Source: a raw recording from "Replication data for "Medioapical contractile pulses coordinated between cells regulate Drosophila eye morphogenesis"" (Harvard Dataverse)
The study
The authors film the apical surface of the retina in intact Drosophila pupae, through the opened pupal case, during lattice remodelling. The collection covers wild-type eyes with F-actin and myosin II reporters, laser ablation of the medioapical network (middle of the apical face) of single lattice cells, and Rho1-overexpressing eyes with F-actin, active-Rho1 or RhoGAP71E reporters.

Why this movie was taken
It is one of at least two Rho1-overexpression recordings with Utr-GFP; wild-type Utr-GFP movies are also deposited. Rho1 is overexpressed in the eye, per the paper transiently with GAL4/GAL80ts; induction time is not given. Grey is Utr-GFP (F-actin). Each ommatidium has four central cone cells and two primary pigment cells, framed by secondary (edge) and tertiary (corner) lattice cells and bristles. Single panel, 63x confocal, 0.081 µm per pixel (about 36 µm across), 170 frames about 7.6 s apart, 0 to about 21.4 min. Pupal age is not in the file (the paper measures at 28 h after puparium formation). No stimulus is listed during recording. One plane per time point, probably a projection of a thin apical stack, so depth is lost. Black borders are probably from drift correction; overall brightness can change with bleaching or focus and is not comparable between movies.

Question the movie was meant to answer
How are F-actin and apical cell shape distributed over time in the retina when Rho1 is overexpressed?

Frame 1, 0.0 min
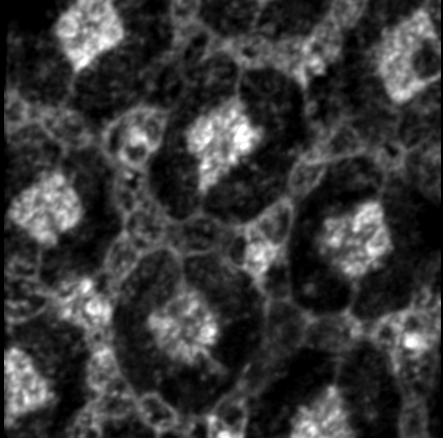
This is the apical face of a living pupal retina, where each ommatidium has four cone cells wrapped by two primary pigment cells, and secondary and tertiary lattice cells and bristles knit neighbouring units together. In other work on this tissue, lattice cells repeatedly contract and relax while settling into narrow edges and compact corners. Active Rho1 normally drives this contractility, promoting actin assembly through formins and activating myosin II through Rho kinase, both at junctions and in the medioapical network. With Rho1 in excess, the movie asks whether that actin still assembles and disperses, and whether apical areas follow.

At the start, the ommatidial plan is intact, but F-actin is very uneven between cell types. Cone cells carry dense, mottled Utr-GFP across their apical faces, whereas the large primary cells have sparse medial actin and are outlined mainly by thin junctions. Lattice cells vary: some show faint meshwork inside clear borders, while others, especially at several corners, hold compact bright actin. These could be lattice cells caught in contraction or actin-rich bristle cells; one frame cannot decide. The lattice also looks irregular in width, which may reflect Rho1 excess or incomplete remodelling, since age is unknown and no wild-type control is shown here.

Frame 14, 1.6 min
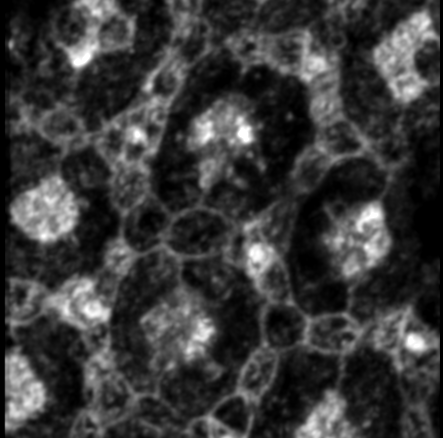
Individual cells are now taking their apical actin apart or building it up independently, within about a minute. The lattice cell between the two central ommatidia, and the one beside it, lose their faint medial meshwork. The first also rounds up and bulges inside a crisp junctional outline, as expected when medial tension falls and junctions are pushed outward. Nearby, another lattice cell shrinks to a small, actin-dense patch, probably a contraction. Such opposite changes argue against focus alone, so excess Rho1 has not locked all lattice cells into contraction; local inactivation of Rho1 and actin turnover probably still work.

Cone cells also switch individually: two in one ommatidium clear their medial actin from about 0.8 min, and one in the central ommatidium thins progressively while its siblings stay dense. Cone-cell actin is therefore less uniform than I described; one was already cleared at the start. The compact corner foci persist, favouring stable bristle-associated actin over brief pulses.

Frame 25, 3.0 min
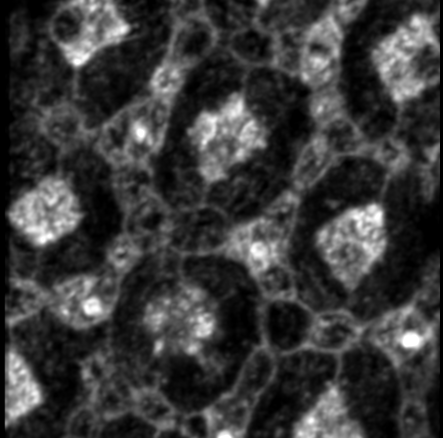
Cone cells are now rebuilding the apical actin they had lost, so their clearing was reversible, with recovery within about a minute. In the upper central ommatidium, the gap at one side of the cone cluster closes from about 2.2 min and is filled by 3.0 min. The ragged outline becomes smoother, but the cluster does not shrink: its actin-filled area rises from about 23 to 27 µm² between 1.5 and 3.0 min. The network therefore refills the apex here without visible contraction. The neighbouring ommatidium also fills in, and one of the two cleared cone cells near the upper-left edge recovers while its sibling lags. The lower central cone cluster thins until about 2.2 min, then only partly regains granular actin.

Lattice cells stay unsynchronised. The rounded cell between the central ommatidia flattens and its crisp outline fades, perhaps partly through focus, while medial actin thickens at the adjacent corner. Another lattice cell empties and rounds by 2.3 min. Excess Rho1 is therefore still compatible with repeated actin assembly and disassembly, probably through local Rho1 activation and inactivation, though Rho activity is not measured here.

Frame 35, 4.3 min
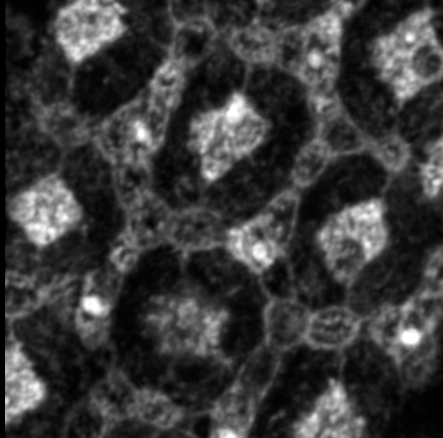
Cells in both the lattice and the cone clusters keep reversing their actin state, and close neighbours do so in opposite directions. Beside the lower central ommatidium, the lattice cell that was empty and round at 3.0 min refills with diffuse medial F-actin from about 3.4 min and ends slightly smaller, while the cell next to it loses its meshwork by about 4.1 min. Another emptied lattice cell at the top of the upper ommatidium rebuilds a mesh from about 3.7 min. This pattern fits local Rho1 pulses, with a contracting cell perhaps stretching its neighbour, though tension is not measured.

The lagging cone cell near the upper-left edge now refills, while one in the right-hand ommatidium thins. Another, at the upper right, stays clear, so the cleared phase varies in length.

Around the left bright focus, actin withdraws from one flank, leaving a narrow band along the primary cell. The focus itself persists, supporting a bristle-associated structure surrounded by labile lattice actin.

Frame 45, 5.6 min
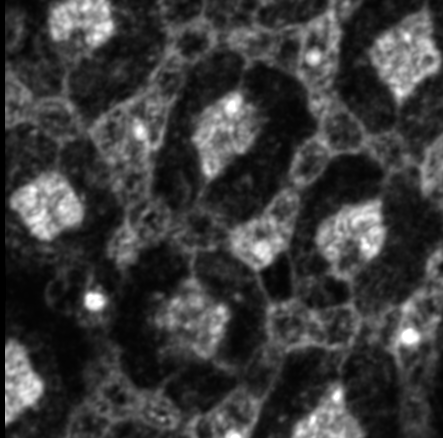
Cone cells keep cycling their apical actin, and even the cell that stayed clear at the upper right now recovers. Its empty patch shrinks steadily from about 4.6 min to a small ring as dense Utr-GFP fills in around it and the cluster becomes more angular, so the long clear phase was a delay rather than a permanent loss. Meanwhile a cone cell in the upper-left cluster empties late in the interval. The lower central cluster passes through scattered bright puncta at about 5.2 min to a denser mesh, perhaps nucleation followed by network growth, though tissue depth could contribute.

Lattice cells also diverge. The cell just below the central bristle corner, which was already losing its meshwork, is emptied almost completely by 4.6 min and stays dark to 5.6 min inside straight junctions, the deepest clearing in the field, while the corner above it stays dense. The cell between the central ommatidia loses its crisp outline and some medial actin, while one of the pair beside the lower central ommatidium gains mesh. The left focus keeps its bright core as surrounding actin fades, which fits a stable bristle structure, but nearby tissue darkens too, so some of that loss may be focus. Excess Rho1 still permits local, reversible actin turnover.

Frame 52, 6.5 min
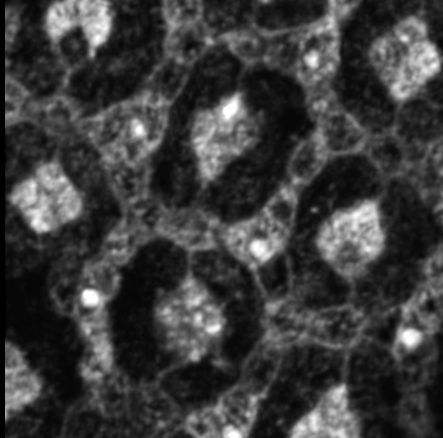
Lattice cells beside the lower central ommatidium are restoring the apical actin that had seemed lost around the left focus. From about 6.1 min, mesh thickens below the focus into a dense strip along the primary cell, and a cell outline emerges above it. Because several borders there sharpen together, part of this return, and of the loss I described before, is probably focus; the strip's continued thickening still suggests real assembly. The focus persists throughout, as a bristle structure should.

Elsewhere, cells still act singly. The lattice cell between the central ommatidia refills with mesh, while the bright corner cell next to it opens gaps in its medial actin but keeps its focus. The upper-left cone cell goes on emptying into a clear, outlined patch that splits the cluster, just as the thinned cone cell in the right-hand ommatidium largely refills. Such opposite turnover again argues for cell-by-cell Rho1 control despite the excess.

Below the lower central cone cluster, thin junctions now enclose a dark, actin-poor cell wedged between the two primary cells, where the upper central ommatidium has a single primary-primary junction. It may be an extra primary cell, a patterning error known in this tissue [PMC2737617], or an intruding lattice cell.

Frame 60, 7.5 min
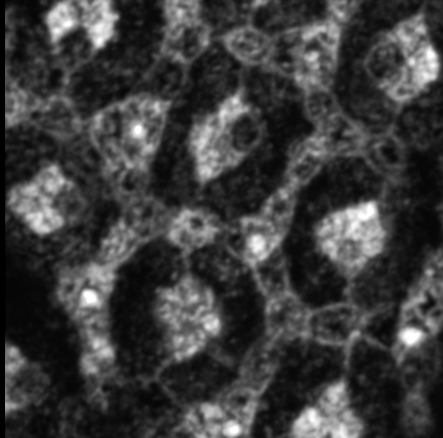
The lattice cell between the two central ommatidia goes from refilling to what looks like a contraction. Its loose mesh thickens from about 6.8 min, and by 7.3 min it has drawn in along its length into a dense ring around a small actin-poor spot, as expected if Rho1-driven assembly and myosin pull the network together, though myosin is not shown. The flank of the adjoining bristle-bearing corner thins and darkens meanwhile, perhaps because it is stretched.

Several cone cells do the reverse. One in the upper-right cluster empties from about 6.8 min into a rounded, outlined cell; one in the upper central cluster follows from 7.0 min, and others at the left and lower left later. Each bulges into its primary cell while its siblings stay dense, favouring local actin loss and relaxation over focus drift.

The bright focus at the upper-right corner fades, so my claim that corner foci are stable does not hold for all, unless it left the imaged depth.

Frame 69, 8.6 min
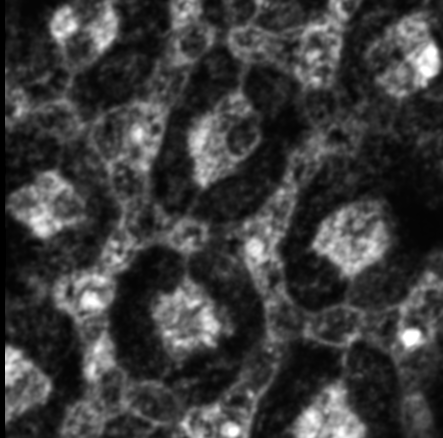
Some of the cone cells that emptied in the last interval are now reassembling apical F-actin, each on its own schedule. In the upper-right cluster, the rounded clear cell fills with mesh from about 7.9 min and loses its bulge. The lower-left cone cell also refills from about 8.4 min. In the left cluster, by contrast, the emptied cell regains little actin and a second, opposite cone cell starts to clear from about 8.2 min, so two of the four are thin at once. The cleared cell in the upper central cluster stays clear inside a firmer outline. The right-hand cluster thins and rounds as one dense angular corner disperses. This again looks like asynchronous assembly and relaxation.

Two lattice cells tighten. The one between the central ommatidia goes on shrinking, from about 15 to 13 µm² between 7.5 and 8.2 min, while its mesh grows slightly denser, as expected of a contracting network; only after about 8.4 min does its Utr-GFP thin, which suggests disassembly following the peak, or loss of focus. Below the left bristle focus, dense actin condenses into a narrow wedge while the mesh between wedge and focus thins, perhaps under pull.

Lattice outlines emerging below the lower central ommatidium, as those at the upper right blur, probably reflect tissue tilt or focus rather than new actin.

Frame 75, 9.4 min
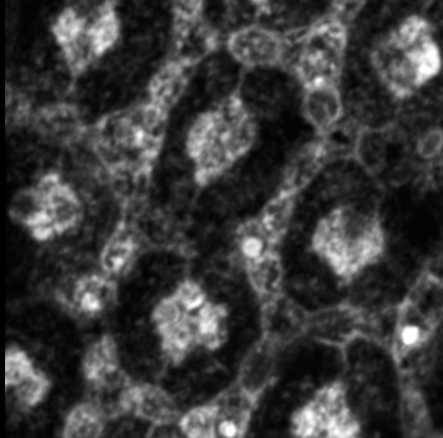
Cone cells keep trading apical actin states, now with the holdout joining in. In the upper central cluster, the cell that had stayed clear shrinks from about 9.0 min as mesh fills it, and by 9.4 min it almost matches its siblings, again suggesting delayed network reassembly with contraction. The upper-left clear cell also partly refills. In the right-hand cluster, by contrast, one cell empties from about 9.0 min, notching a cluster whose other cells stay dense, and a left-hand cone cell clears at its outer side. Such neighbouring contrasts make these changes hard to explain by focus.

Lattice changes are less certain. The lattice cell between the central ommatidia and those around the left bristle focus lose mesh and borders together while outlines sharpen at the upper right, so the tissue has probably tilted or shifted in depth. The dense wedge below that focus also loosens and dims, perhaps partly through real disassembly. More convincingly, lattice cells along the upper central ommatidium's left flank gain mesh.

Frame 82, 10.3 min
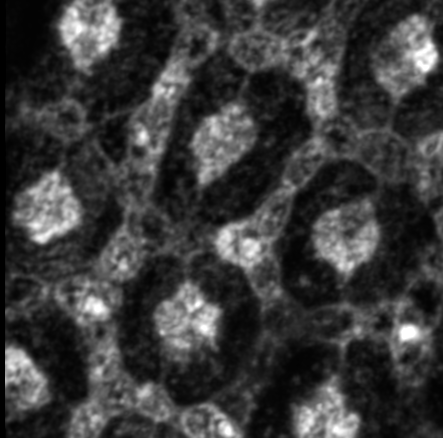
Cone cells are restoring their apical actin networks, bringing several clusters closer to uniform. The gap in the upper-left cluster closes. In the left cluster, one cleared cell has refilled by 9.9 min and the outer one is still filling at 10.3 min, as the cluster regains an angular outline. The right-hand cluster's notch fills more slowly and incompletely.

The record jumps between 9.6 and 9.75 min: the whole field changes in one step by as much as it normally does over four or five frames, so a short pause, a refocus or both probably lies there. Changes that fall on this step have no reliable speed. They include much of the left cluster's recovery and the return of borders between the central ommatidia as those at the lower right blur.

Lattice cells nevertheless keep exchanging states. To the right of the upper central ommatidium, a rounded, clear cell was already narrowing and gaining mesh by 9.5 min and is narrow and actin-dense after the jump, probably a contraction. Beside the bristle-like focus between the central and right-hand ommatidia, a patch of lattice actin builds from about 9.1 min, brightens across the jump and goes on rising to about 10.3 min, so real assembly is likely. In contrast, the small, dense cell at the lower central ommatidium's upper-left flank widens into looser mesh, suggesting relaxation.

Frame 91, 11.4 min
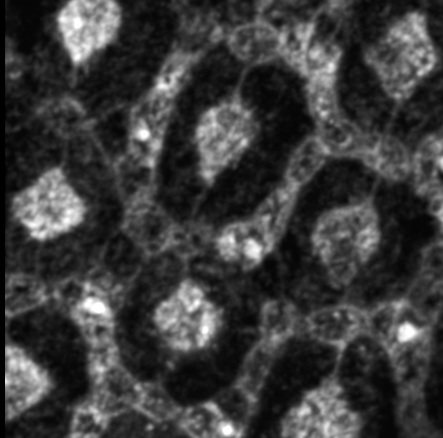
Lattice cells are again swapping apical actin states with close neighbours. Between the upper and lower central ommatidia, a cell with a dark centre gains mesh and broadens by 11.4 min, while the dense cell on its left flank disassembles its network and clears, as if one cell's pulse ends while its neighbour's begins. Between the upper-right and right-hand ommatidia, a broad, rounded lattice cell narrows from about 10.6 to 11.4 min and gains denser mesh at its core, probably a contraction.

Cone cells continue their own cycles. In the right-hand cluster, the notch fills, but the opposite cone cell loses its dense corner from about 11.0 min and becomes a pale, outlined lobe. In the upper-right cluster, a dense patch persists until about 11.1 min and then disperses. The lower central cluster rounds into a more compact mesh as its lower edge fills in.

Borders to the lower right sharpen together while those beside the lower central ommatidium fade, so focus or tilt probably accounts for those changes.

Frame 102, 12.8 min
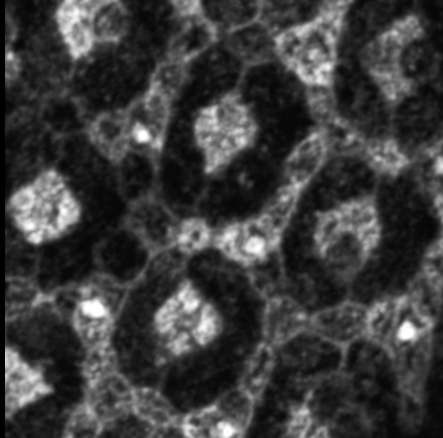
The lattice cell between the upper and lower central ommatidia, which was broad and diffuse at 11.4 min, now contracts. Its mesh condenses from about 11.6 min, and by 12.2 min it is a small, dense ring, consistent with Rho1-driven assembly followed by myosin pull, though neither is measured. The cell beside the left bristle focus of the upper ommatidium does the same later: a triangular cell with an actin-poor centre gains mesh until 12.5 min and is compact by 12.8 min. The cell just below it empties and rounds over the same period, perhaps relaxing or being stretched by that pull.

Cone cells mostly go the other way. One in the right-hand cluster clears from 11.6 min, the lower-right cluster loses much of its mesh by 12.2 min, and single cells then empty in the upper-right and upper-left clusters. The left and both central clusters stay dense, so focus alone cannot explain this. Relaxation now overlaps across several ommatidia, but the staggered onsets suggest separate cycles rather than one shared signal.

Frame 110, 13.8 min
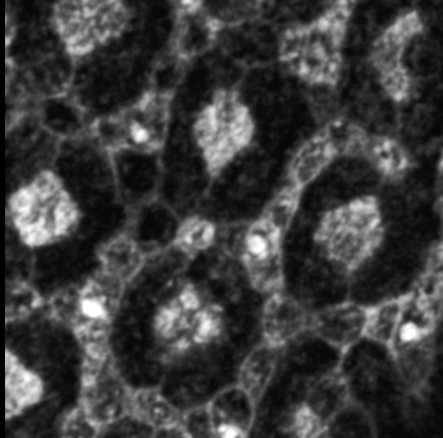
Neighbouring lattice cells have exchanged states at the upper-left flank of the lower central ommatidium. The large, empty cell draws in to a smaller crisp ring by 13.2 min, then fills with mesh and is compact by 13.8 min. Its apex shrinks before much medial actin is visible, so junctional tension or neighbour mechanics may start the contraction, with the medial network following. The adjacent cell loses its diffuse mesh by about 13.2 min and stays clear, perhaps relaxing or stretched. At the central bristle corner, mesh disperses from one flank and thickens below the persistent focus, suggesting that lattice cells around a stable bristle turn over actin separately.

Cone cells in the right-hand and upper-left clusters refill, the latter mainly after 13.4 min, while the upper-right one stays clear. The lower central cluster instead thins into separated patches, its lower cell fading first. Lower-right borders sharpen as upper ones blur, so focus may contribute there, but these opposite local changes still favour cell-by-cell turnover.

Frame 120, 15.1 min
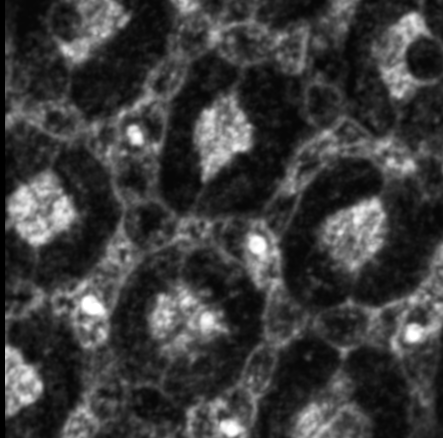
The lattice cell between the upper and lower central ommatidia is ending its contraction. Its small, dense ring loosens from about 14.2 min and by 15.1 min is a diffuse mesh with a weak outline, so the compact state lasted roughly two minutes before actin dispersed. The cell below the upper ommatidium's left bristle focus does the reverse: clear and rounded at 13.8 min, it fills with mesh from about 14.4 min and then draws in, probably as Rho1-driven assembly resumes. Here mesh precedes shrinkage, unlike the neighbouring case in my last note, so the order is not fixed.

Cone cells remain out of step. One in the upper-left cluster empties from about 14.4 min, soon after that cluster had refilled, while the upper-right clear cell stays empty and becomes rounder and sharply outlined, consistent with low medial tension. The lower central cluster partly rejoins its separated patches.

The dense lattice mesh near the upper-right cluster disperses, but neighbouring borders sharpen with it, so focus may contribute.

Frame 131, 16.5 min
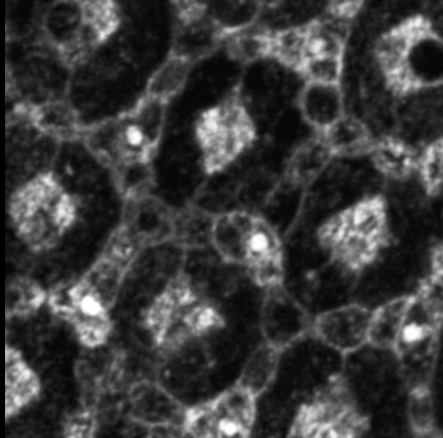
Lattice cells around the ommatidia mostly move toward low medial actin, while a few tighten. The cell on the upper central ommatidium's right flank clears its centre from about 15.6 min as its junctional ring brightens. Borders above it sharpen too, and the corner focus I reported fading at 7.5 min seems to reappear, so focus contributes here and that focus may simply have left the imaged depth. More locally, the cell beside the central bristle focus trades diffuse mesh for a rounded, firmly outlined apex from about 16.0 min, and one right of the lower central ommatidium empties. The cell below the upper ommatidium's left bristle focus instead stays compact, and mesh closes in around its lower neighbour's dark centre.

Cone cells remain unsynchronised. The pale lobe in the lower-right cluster refills quickly, whereas the left cluster opens a lower gap and the lower central cluster loses mesh along its lower side. The upper-right clear cell does more than stay open: its remaining speckled signal halves between 15.1 and 16.5 min, leaving a smooth, sharply round disc a little over 3 µm across. That could be an extremely relaxed apex, or a swelling or vacuole that excludes the probe; the actin reporter alone cannot tell them apart.

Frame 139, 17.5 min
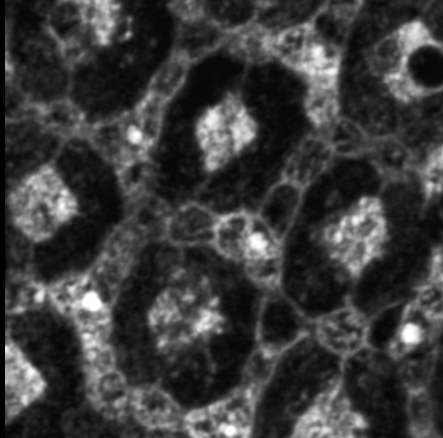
The lattice cell on the upper central ommatidium's right flank turns from relaxed to contracted in under a minute. Its clear, rounded apex gains faint mesh at 16.8 min, shrinks as that mesh thickens, and by 17.3 min is a narrow, dense patch joined to the bristle corner. Actin assembly accompanies shrinkage here, consistent with a Rho1-driven pulse. The dense lattice patch farther right disperses over the same period.

Two neighbouring pairs trade states. Beside the right-hand bristle focus, one cell empties by 17.3 min while the next fills with mesh and shrinks; beside the central focus, the rounded cell condenses as its neighbour clears inside a firmer outline. Relaxing cells may be stretched by contracting ones. Mesh also thickens into a strip below the left focus.

In the upper-right cone cluster, a second cell thins while the clear one stays empty. The left cluster closes its gap, but the lower central network remains fragmented.

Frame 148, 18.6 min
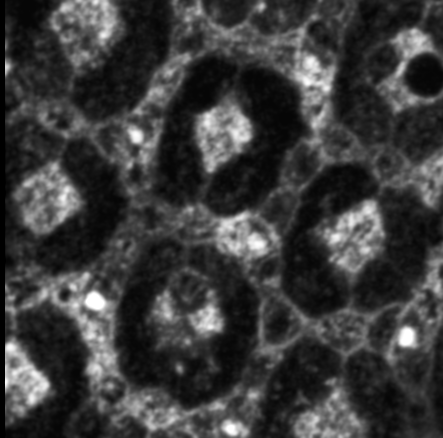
The upper-left cone cluster rebuilds its apical actin just as the lower central one loses more. In the former, mesh fills the emptied cone cell from about 18.0 min and joins its siblings into one dense, compact cluster by 18.5 min. In the latter, the upper cone cell clears into an outlined ring by 18.2 min, while the lower one keeps only scattered puncta and the flanking cells stay dense. Such contrast within one cluster again points to cell-by-cell turnover.

At the central bristle corner, the condensing lattice cell fills its dark core and becomes uniformly dense by about 18.0 min, probably near peak contraction. The clear cells beside it and right of the lower central ommatidium regain faint mesh, while the contracted patch on the upper ommatidium's right flank opens a gap, perhaps starting to disperse.

A second upper-right cone cell is now clear. Its long-empty sibling has about a third or less of the signal of other cleared cone cells and none of their speckle. Emptied lattice cells have been equally dark, so near-complete loss of medial actin could explain it, but the smooth, round outline also fits a vacuole-like structure that excludes the probe.

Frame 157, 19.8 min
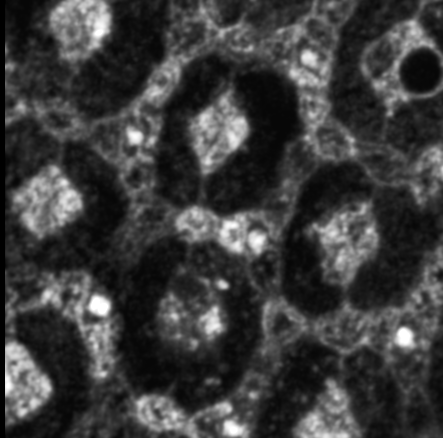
The lattice cell between the upper and lower central ommatidia begins another contraction, the third compact state it has shown, about five minutes after the last one began to loosen. Its diffuse mesh gathers into a small ring by 19.2 min and fills in by 19.8 min, so this cell can repeat the assembly cycle, probably by reactivating Rho1 and myosin. The intervals between its compact states, from about 8.2 to 12.3 and from 14.3 to 19.8 min, are unequal, so this is not a strict clock. A lattice cell below the lower central ommatidium similarly condenses into a dense oval. Meanwhile the patch on the upper ommatidium's right flank loosens, confirming its dispersal, and the cell below it gains a firmer, rounder outline. At the central bristle corner, the dense cell shrinks away from the focus and reopens a dark centre.

In the lower central cluster, the cleared upper cone cell's cortical ring breaks up from about 19.4 min and a bright punctum appears beside it by 19.8 min, perhaps from condensed fragments. The surrounding left border also fades, so focus may contribute. The second clear cone cell at the upper right enlarges beside its unchanged dark sibling.

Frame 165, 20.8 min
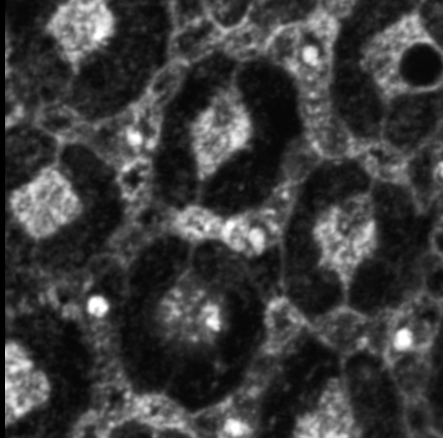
The lattice cells around the left bristle focus dismantle their actin in sequence. The dense strip below the focus disperses mostly by 20.3 min, while the mesh on its other side thins until 20.8 min. The focus stays bright and the nearby left-hand cone clusters stay dense, so real disassembly is more likely than focus drift and fits falling Rho1 activity. The dense oval below the lower central ommatidium also loosens, and the cell on the upper ommatidium's upper-left flank clears inside a firmer outline.

Other lattice cells assemble actin. The clear cell between the upper-right and right-hand ommatidia fills with mesh and narrows from about 20.3 min, probably contracting, and the ring below the upper ommatidium's left focus brightens around a dark centre.

The second upper-right cone cell refills by about 20.6 min, yet its dark, round neighbour is unchanged. That contrast favours a persistent, probe-excluding structure such as a vacuole over an ordinary relaxed phase. In the lower central cluster, the cleared cell regains diffuse puncta and the bright punctum beside it disappears.

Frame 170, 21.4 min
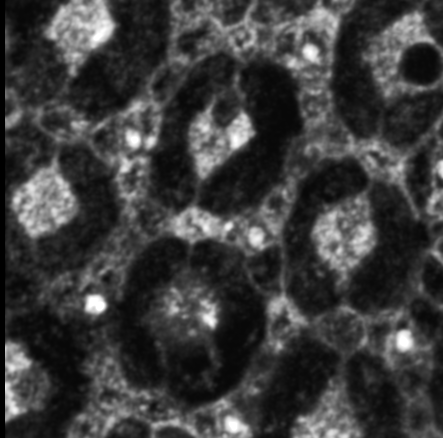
Cone cells are still switching their apical actin one at a time as the recording ends. In the upper central cluster, the top cell clears from about 20.9 min and by 21.1 min is a dark, outlined gap, while its siblings stay dense. One cell in the lower-left cluster pales from about 21.0 min, whereas the right-hand cluster regains mesh across its upper gap, leaving only a small dark pocket. Below the lower central cluster, borders again flank a dark area between the primary cells, where I saw a junction-bounded cell at about 6 min. Its return fits an actin-poor extra cell that drifts in and out of focus better than a newly expanded cone cell.

At the central bristle corner, the dense lattice cell disperses to a small remnant beside the unchanged focus as the cell below clears inside a firmer outline, so its contraction has ended. The ring below the upper ommatidium's left focus fills its dark centre, probably through renewed Rho1-driven assembly.

Through 21 min, excess Rho1 has allowed reversible, largely unsynchronised actin turnover; without wild-type cells in this field, altered pulse strength or timing cannot be judged from it alone.

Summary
Retinal cells repeatedly build and dismantle apical F-actin, probably because local Rho1 activity drives actin assembly and myosin pulling, then falls. The movie shows only the actin and cell outlines. Lattice cells alternate between rounded, clear apices and smaller, mesh-filled ones, often out of phase with neighbours. The cell between the two central ommatidia reaches three compact states: about 7.3 to 8.4 min, 12.2 to 14.3 min, and again by 19.8 min, with diffuse mesh between them. The cell on the upper central ommatidium's right flank is clear at 16.5 min, dense by 17.3 min and loosening by 18.6 to 19.8 min.

Cone cells switch individually: the upper-left cluster has a cleared cell at 6.5 and 16.5 min but is full at 11.4 and 21.4 min. Most recover within minutes, although one upper-right cell clears from about 12.5 min and turns into a smooth black disc by about 16.5 min. Primary cells remain actin-poor medially throughout, and most bright corner foci, probably bristles, persist. Some shared border changes reflect focus, and the record jumps between 9.6 and 9.75 min, so speeds across that step are unreliable.

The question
The movie answers this partly. With Rho1 overexpressed, F-actin is densest in cone cells and the corner foci, variable in lattice cells and sparse in primary cells (0.0, 6.5, 11.4, 16.5 and 21.4 min). The lattice and cone networks change reversibly and largely without synchrony. Dense medial actin usually accompanies a small apex and clearing a rounded one (7.5 to 8.2 and 16.5 to 17.3 min), but the order varies: one lattice cell shrank before filling by 13.2 to 13.8 min, and a cone cluster refilled without shrinking by 3.0 min. In the deposited wild-type Utr-GFP movies, 14 of 16 sampled cone clusters stay filled, one opens a cell-sized gap and one shows only small holes, whereas all eight clusters here, and five of six followed in the second Rho1 movie, lose a cell's actin at least once. Cone-cell clearing may therefore be enhanced by Rho1, but the wild-type movies are shorter, were sampled at intervals and may differ in age. Rho1 and myosin are not imaged, and depth shifts limit reading of intensity.

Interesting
1. Cone cells of one cluster clear and refill separately (upper-left at 6.5 and 16.5 min; two opposite cells of the left cluster at 9.1 min; upper central at 21.4 min). Each cell may run its own Rho1 cycle. I am fairly confident of the asynchrony but not its cause. Imaging active Rho1 with F-actin in age-matched wild-type and overexpressing cone cells would test it.

2. One upper-right cone cell becomes a sharply round disc about 3.3 µm across. Its residual speckle fades between about 14.6 and 17 min and it then stays uniformly dark to the end, darker than other cleared cone cells though no darker than emptied lattice cells. It cleared and refilled earlier, so this could be an extreme relaxed state, or a vacuole or swelling that excludes the probe. I am unsure. Membrane and cytosolic markers in z-stacks would distinguish these.

3. The lower central ommatidium looks abnormal. Its cone cluster goes from compact at 11.4 min to fragmented, punctate actin at 21.4 min, its dense area falling from about 23 to 13 µm², and a junction-bounded, actin-poor cell lies between its primary cells (clearest at 6 to 7 min). This may be a patterning error plus network failure from prolonged Rho1 excess, or a long relaxed phase. Confidence is low because focus may contribute; longer z-stack movies with a junction marker, varying induction time, would help.

